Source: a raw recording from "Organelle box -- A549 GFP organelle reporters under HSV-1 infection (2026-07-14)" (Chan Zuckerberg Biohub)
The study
Live human A549 lung adenocarcinoma cells, each well carrying one GFP-tagged organelle marker, are left uninfected or given mCherry-tagged herpes simplex virus 1 (HSV-1) at MOI 3, and imaged on a spinning-disk confocal.

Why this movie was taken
It is one of 32 infected fields (wells C1, D1) filmed with this marker, alongside 16 uninfected control fields (wells A1, B1); nobody chose it for what it shows. Four panels show one field. Top left: GFP-tagged NCLN, an endoplasmic reticulum marker, as a maximum projection that may not span the whole cell depth. Top right: label-free phase, one plane. Bottom left: the virus's mCherry, which fills infected cells, one plane. Bottom right: Hoechst (DNA), one plane. There are 7 frames, 3 h apart, from 0 to 18 h after virus was added; 0.351 µm per pixel. Cells can move, divide or detach unseen between frames. Fluorescence is reduced in size and shown with gamma 0.7 at fixed contrast; the brightest parts can saturate. There is no correction for bleaching, drift or focus. Fields of one well may overlap.

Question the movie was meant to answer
Do the NCLN-GFP signal, cell shape, viral mCherry and Hoechst-stained nuclei change over 18 h after HSV-1 is added, and if so when and in which cells?

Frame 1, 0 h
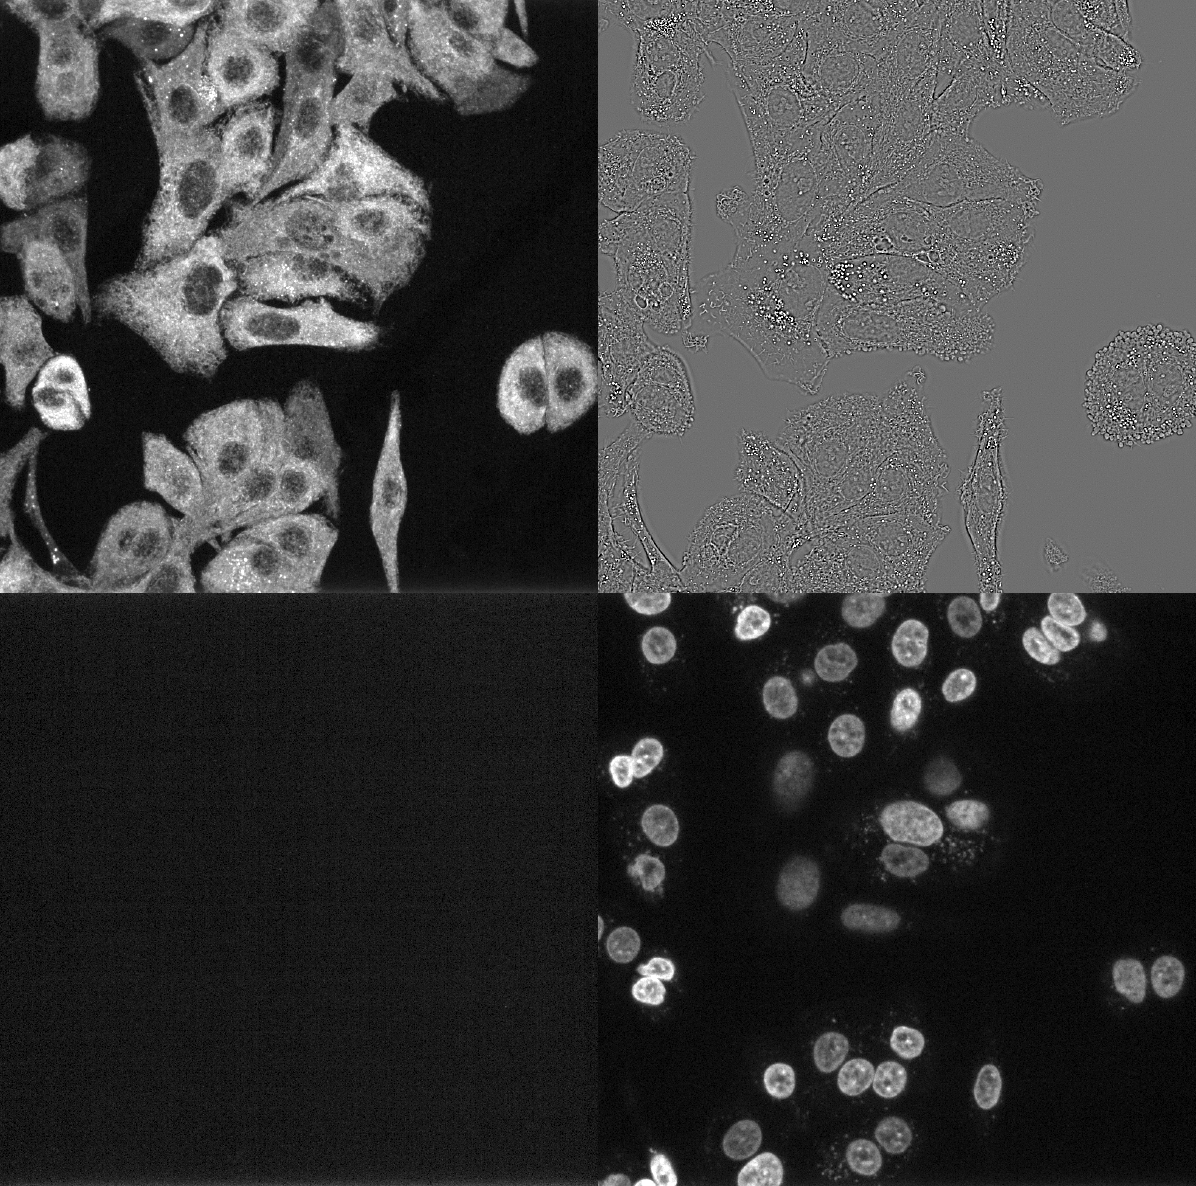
These A549 cells are alveolar-type carcinoma cells growing in flat islands, and at 0 h they look like a healthy culture with no sign yet of viral gene expression. NCLN (nicalin) is an ER membrane protein that, from other work, belongs to a complex assisting the Sec61 translocon with multipass membrane proteins, so its GFP tag shows where the ER lies. Here the ER fills the cytoplasm to the spread cell margins and leaves the nuclei darker; its level differs between neighbours even before infection takes hold. Small gaps in the ER of some central cells probably mark vacuoles or lipid droplets, which phase shows as refractile granules.

HSV-1 is known to deliver its genome to the nucleus, replicate there, and use the ER to make its glycoproteins. Its capsids leave through the nuclear envelope, which is continuous with the ER. The experiment asks how that takeover alters ER, cell shape and chromatin. mCherry is at background everywhere, as expected, since the virus must enter and express its genes before the reporter can accumulate; this says nothing about which cells have bound virus. Nuclei are mostly smooth ovals with textured chromatin. A few are brighter and more compact or irregular, so not every later abnormal nucleus can be blamed on virus.

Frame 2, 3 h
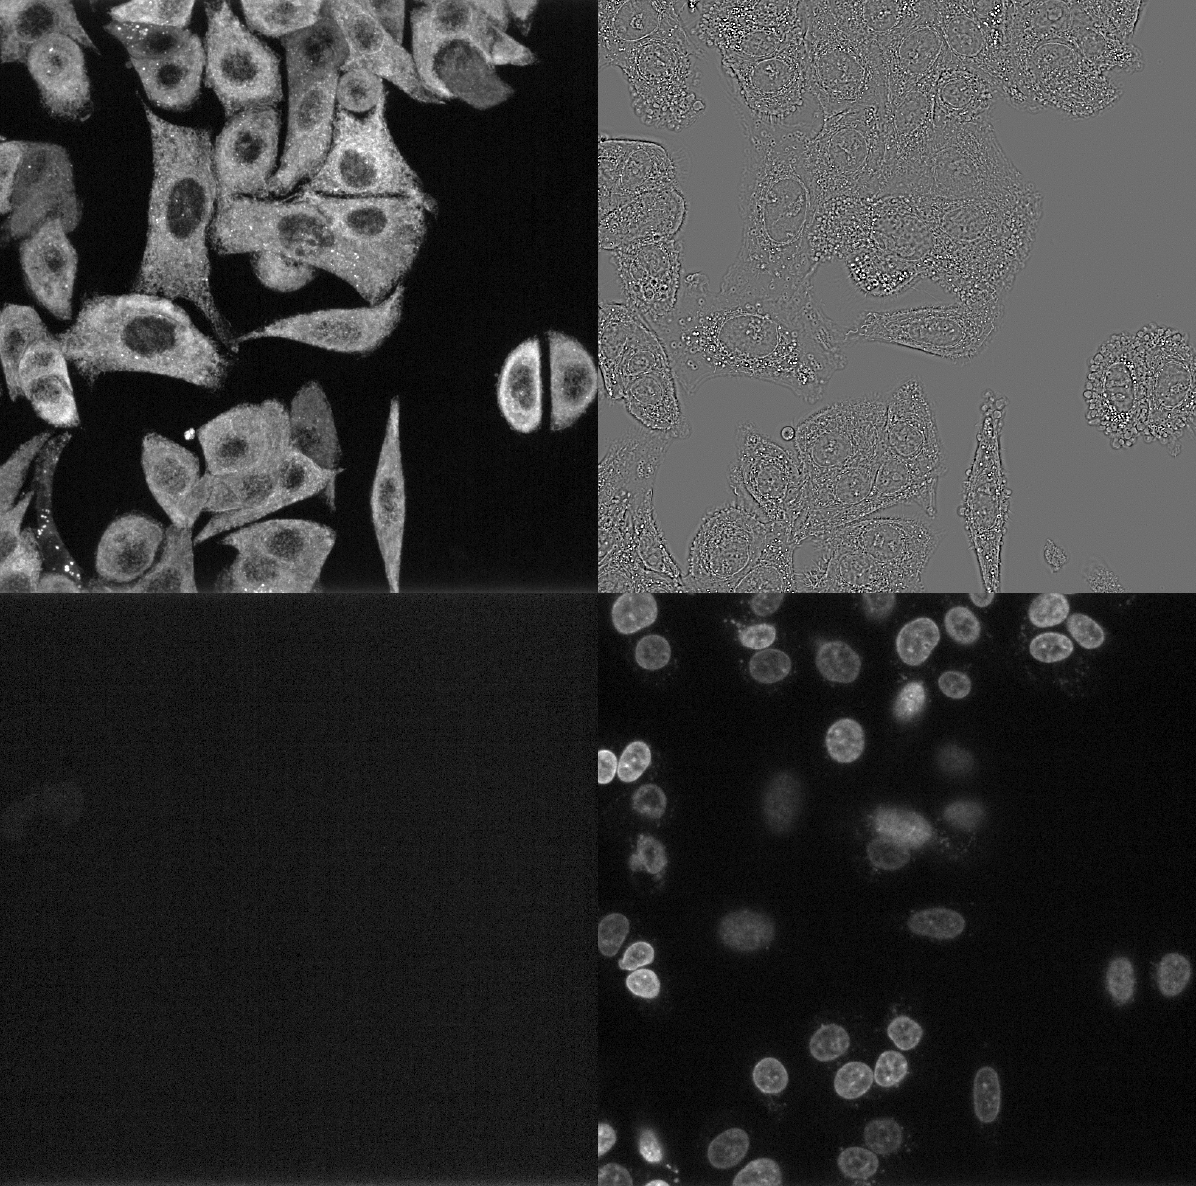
The first viral gene expression is just detectable: one cell at the left edge of the field, with a dim NCLN signal, carries mCherry barely above background, while its neighbours remain dark. From other work, HSV-1 starts transcribing within hours of entry, so 3 h is plausible, but the dark cells may simply have less reporter so far.

The cells have moved and loosened from one another. In the central island, gaps open where neighbours had touched, the lowest cell becomes a tapered spindle, and the isolated pair is now split by a clear cleft. Cell-covered area slips from about 55% to 52% of the field, whereas uninfected A549 cells spread from about 55% to 61% over the same interval. That contrast suggests exposure to virus already halts spreading and loosens contacts, although these cells lack detectable mCherry. HSV-1 can weaken adhesion and rearrange actin, which may act before the reporter shows; how any one cell crawls is still within normal A549 behaviour.

The ER still fills the cytoplasm around intact nuclei, with no collapse or consistent redistribution; NCLN dims slightly, by no more than in uninfected cells. Nuclei remain ovals, without marginated chromatin; their generally weaker Hoechst also occurs in uninfected wells, so it need not mean DNA loss.

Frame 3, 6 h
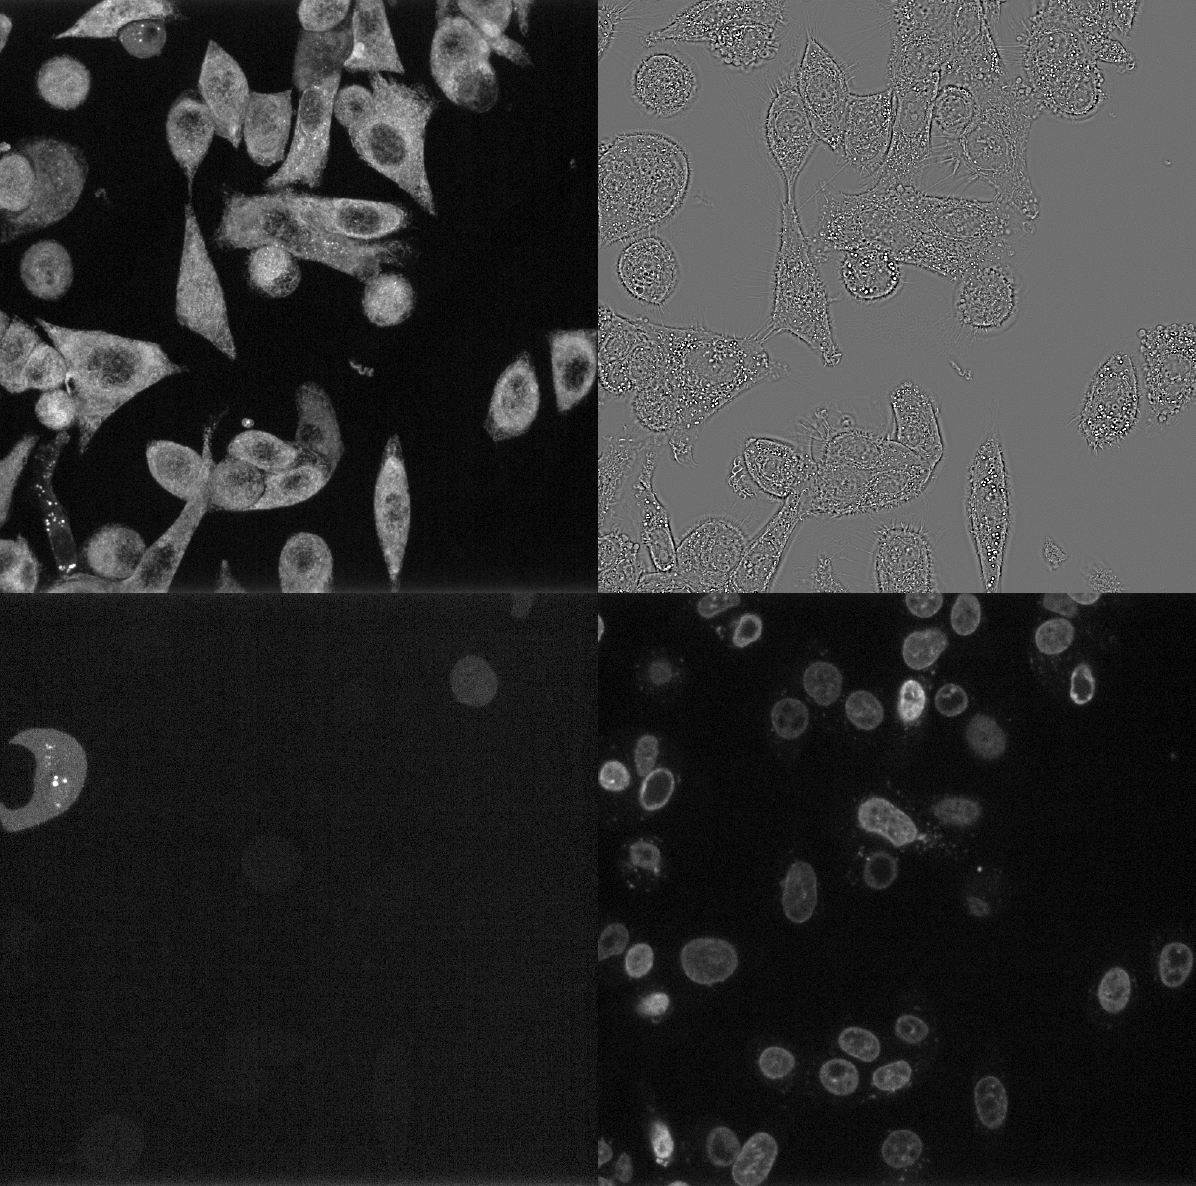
Infection has moved from first detectable expression to overt takeover in a few cells. The cell at the left edge that was barely positive at 3 h now fills with mCherry, including bright puncta of unknown nature, as it wraps around a dark neighbour. A second, rounder cell at the upper right has switched on, and a few others are just above background. Both clear positives have hollow nuclei with Hoechst confined to a rim. In HSV-1 infection, growing replication compartments push host chromatin against the envelope (PMC6832731), which probably explains this. About a quarter of the measurable nuclei are rimmed, some in cells with little or no mCherry, so reporter level is an incomplete readout of infection.

Adhesion is failing more widely: the central island breaks apart, several cells round up, and others shrink to tapered bodies, one still tethered to a neighbour by a thin strand. Cell cover drops to about 38% of the field, while uninfected cells have by now spread further and keep their contacts. The loosening is therefore a response to the infected conditions, probably to the virus itself, and it reaches cells before their reporter is visible. The ER persists and packs into smaller footprints; projection through thicker cells can itself blur the nuclear shadow.

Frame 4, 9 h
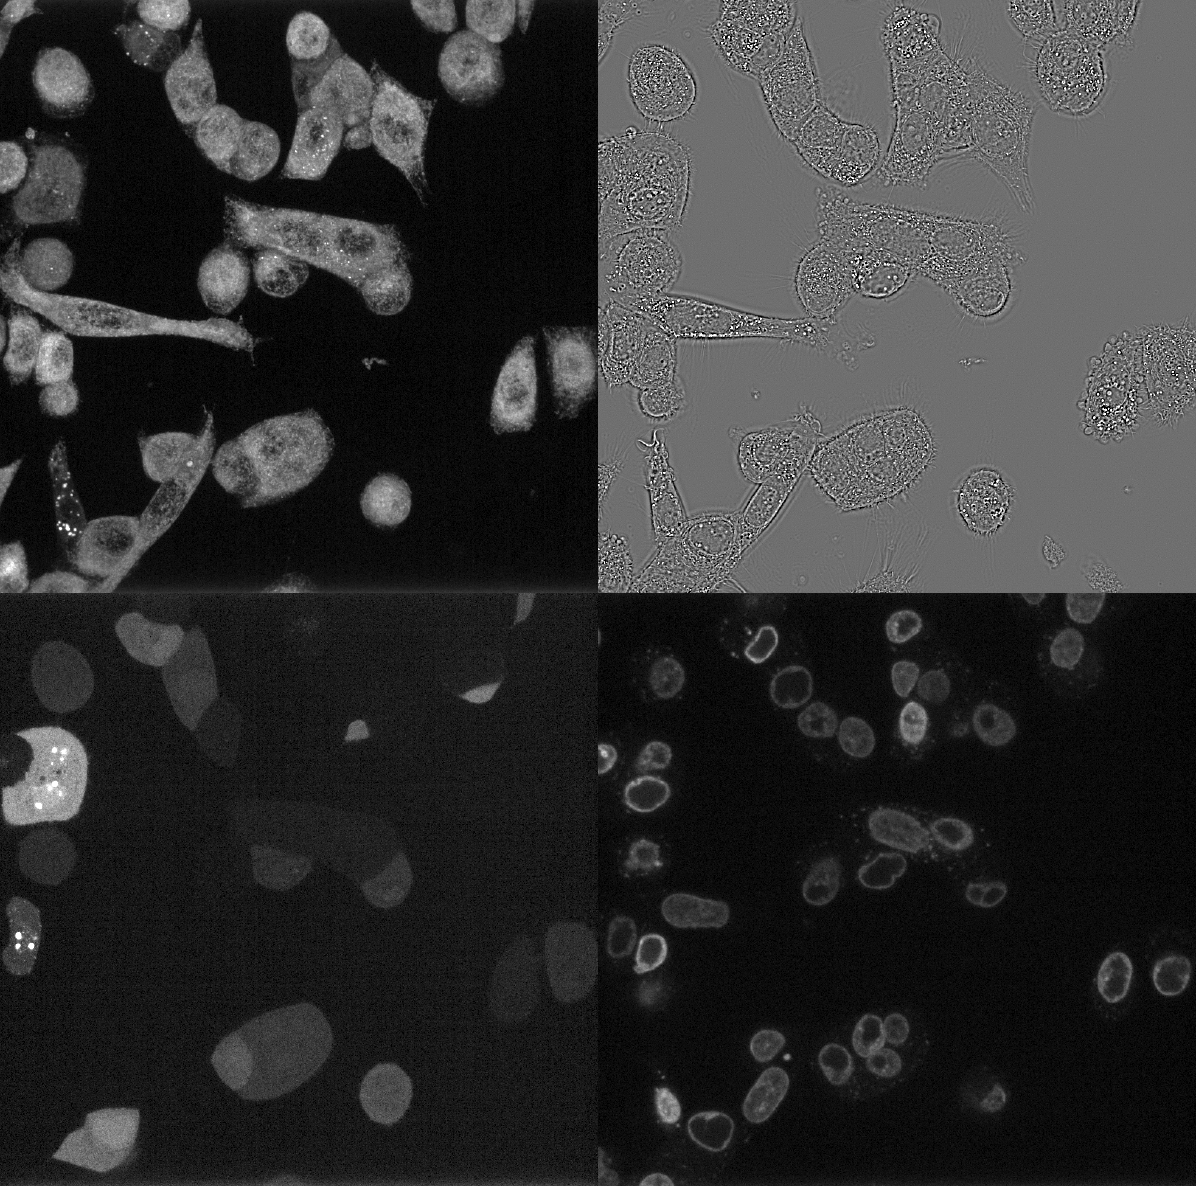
Infection now spreads from a few early cells into a broad wave of viral gene expression. mCherry appears at widely differing levels across most clusters, and the early cell at the left edge brightens and gains more puncta. This spread in timing probably reflects different viral doses and cell states at MOI 3.

Some neighbours may also be fusing. The lower cluster had distinct cell borders at 6 h, but most of it is now one smooth body with at least three nuclei, continuous NCLN and even mCherry. The central island likewise loses an internal ER border. HSV-1 glycoproteins can drive fusion at the cell surface, although tight packing could hide membranes.

Hollow, rimmed nuclei are more common, consistent with expanding replication compartments. A lower spindle rounds up as it turns mCherry-positive, yet a spread cell near the left edge elongates without detectable mCherry, so shape alone does not mark infection. The ER stays widespread, but small bright NCLN puncta become clearer in several cells, perhaps local ER clustering.

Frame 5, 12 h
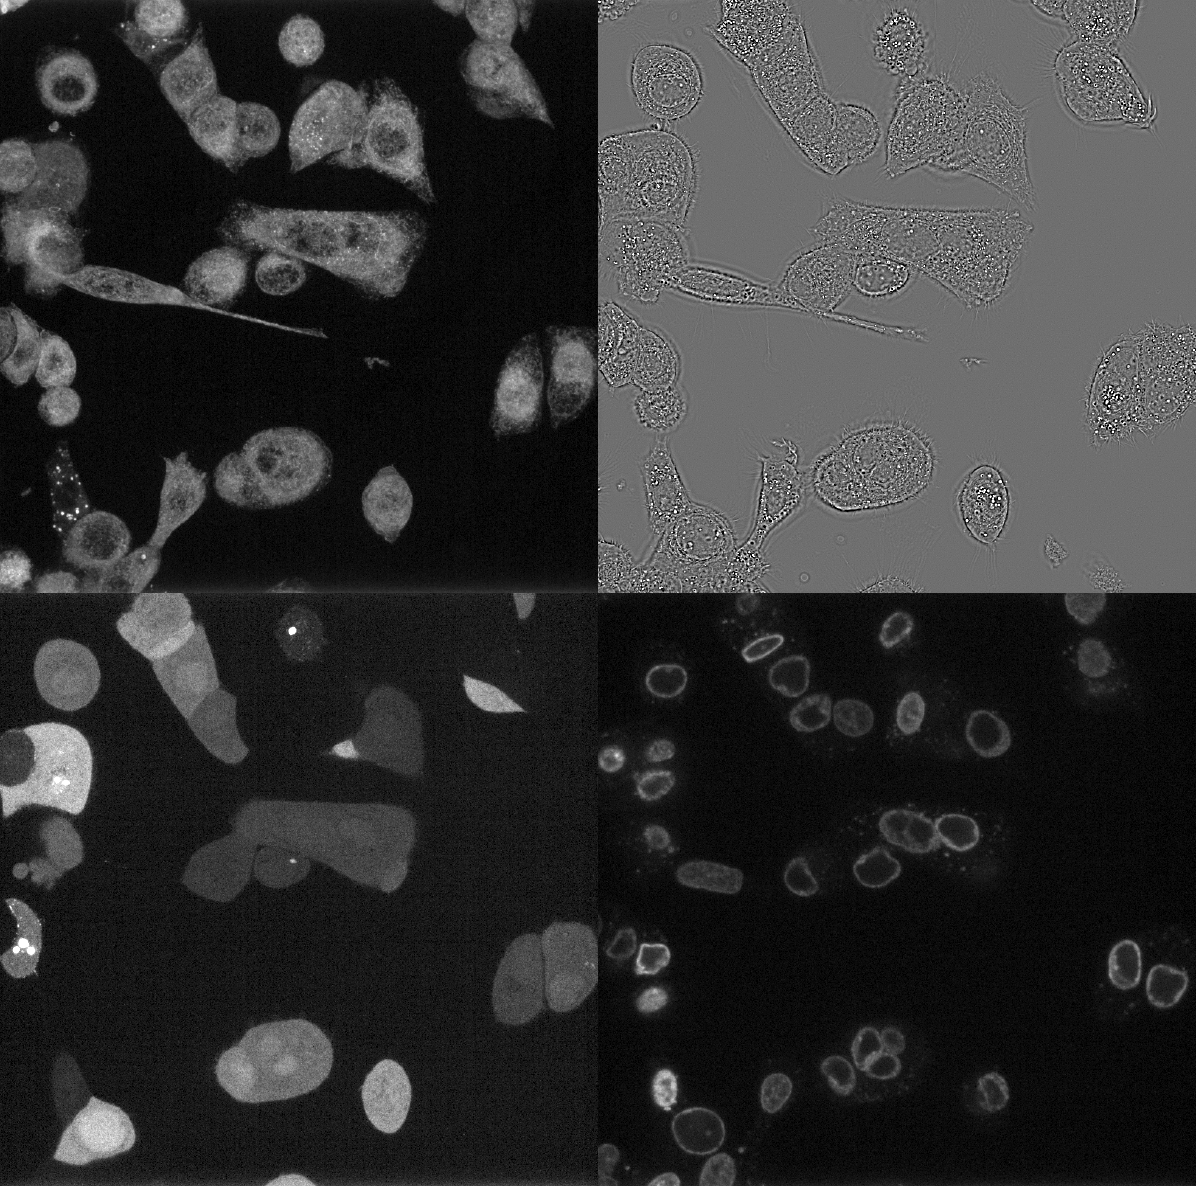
The infected cells are moving deeper into viral expression and nuclear takeover, with mCherry rising in most cells already positive. Chromatin margination can now be followed in single nuclei: the round cell at the upper left and the spread triangular cell right of the upper cluster had textured chromatin at 9 h and now have Hoechst-rimmed, hollow nuclei. The triangular cell is only dimly mCherry-positive, so nuclear remodelling need not await strong reporter. Growing replication compartments probably drive this; the rimmed nucleus at the lower left also enlarges.

The fusion question stays open. In the central island, the rounded end cell that was distinct and more mCherry-rich at 9 h flattens against the main body and loses its visible NCLN border, but its tip still holds about one and a half times the island's mCherry, so the two cytoplasms have not fully mixed. The lobe of the lower multinucleate body likewise keeps more mCherry than the rest, behind a persisting NCLN border, and may be a separate cell pressed against it. The upper-left chain keeps sharp mCherry steps, so contact alone does not mean fusion.

The ER remains distributed around the nuclei, without general collapse. The mCherry-negative spindle keeps textured chromatin and draws its broad end into a thin process.

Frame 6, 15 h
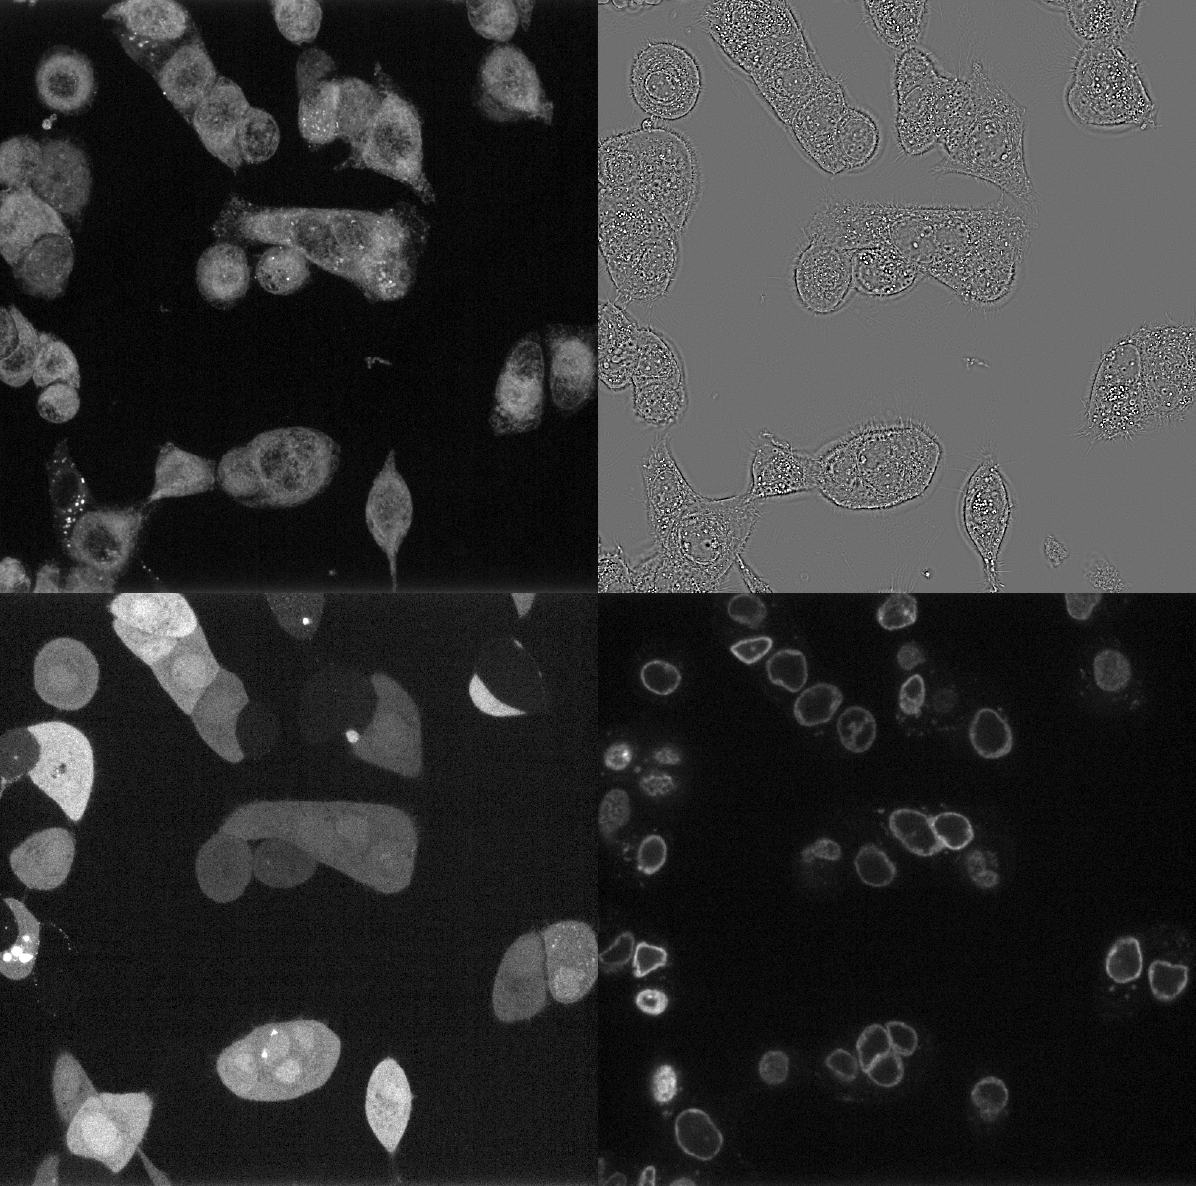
Viral expression keeps climbing while infected nuclei advance at their own pace. mCherry rises in the upper-left chain, the central island and the lower multinucleate body, whose nuclei stand out more sharply and where bright mCherry puncta appear beside one nucleus. The cell ending the upper-left chain turns its textured nucleus into a Hoechst rim with internal clumps, though its mCherry is barely above background. Replication compartments are probably excluding its chromatin before much reporter builds up.

Shape changes run both ways: the mCherry-rich oval cell at the lower right draws out two processes as its nucleus hollows, so late infection still permits cytoskeletal remodelling rather than only rounding. The long mCherry-negative spindle is gone; it may have retracted into the left cluster, where a mCherry-dark cell with a textured nucleus appears, or detached. Beside the triangular cell, the mCherry-rich wedge dwindles to a bright bead, probably as that cell body shrinks or is covered.

The rounded cells beneath the central island still carry less mCherry than the island they touch, which argues against fusion there. The lobe of the lower body nearly catches up in mCherry, but its NCLN border persists, so parallel expression explains this at least as well as mixing. The ER still surrounds the nuclei, with NCLN puncta clearer in a few cells.

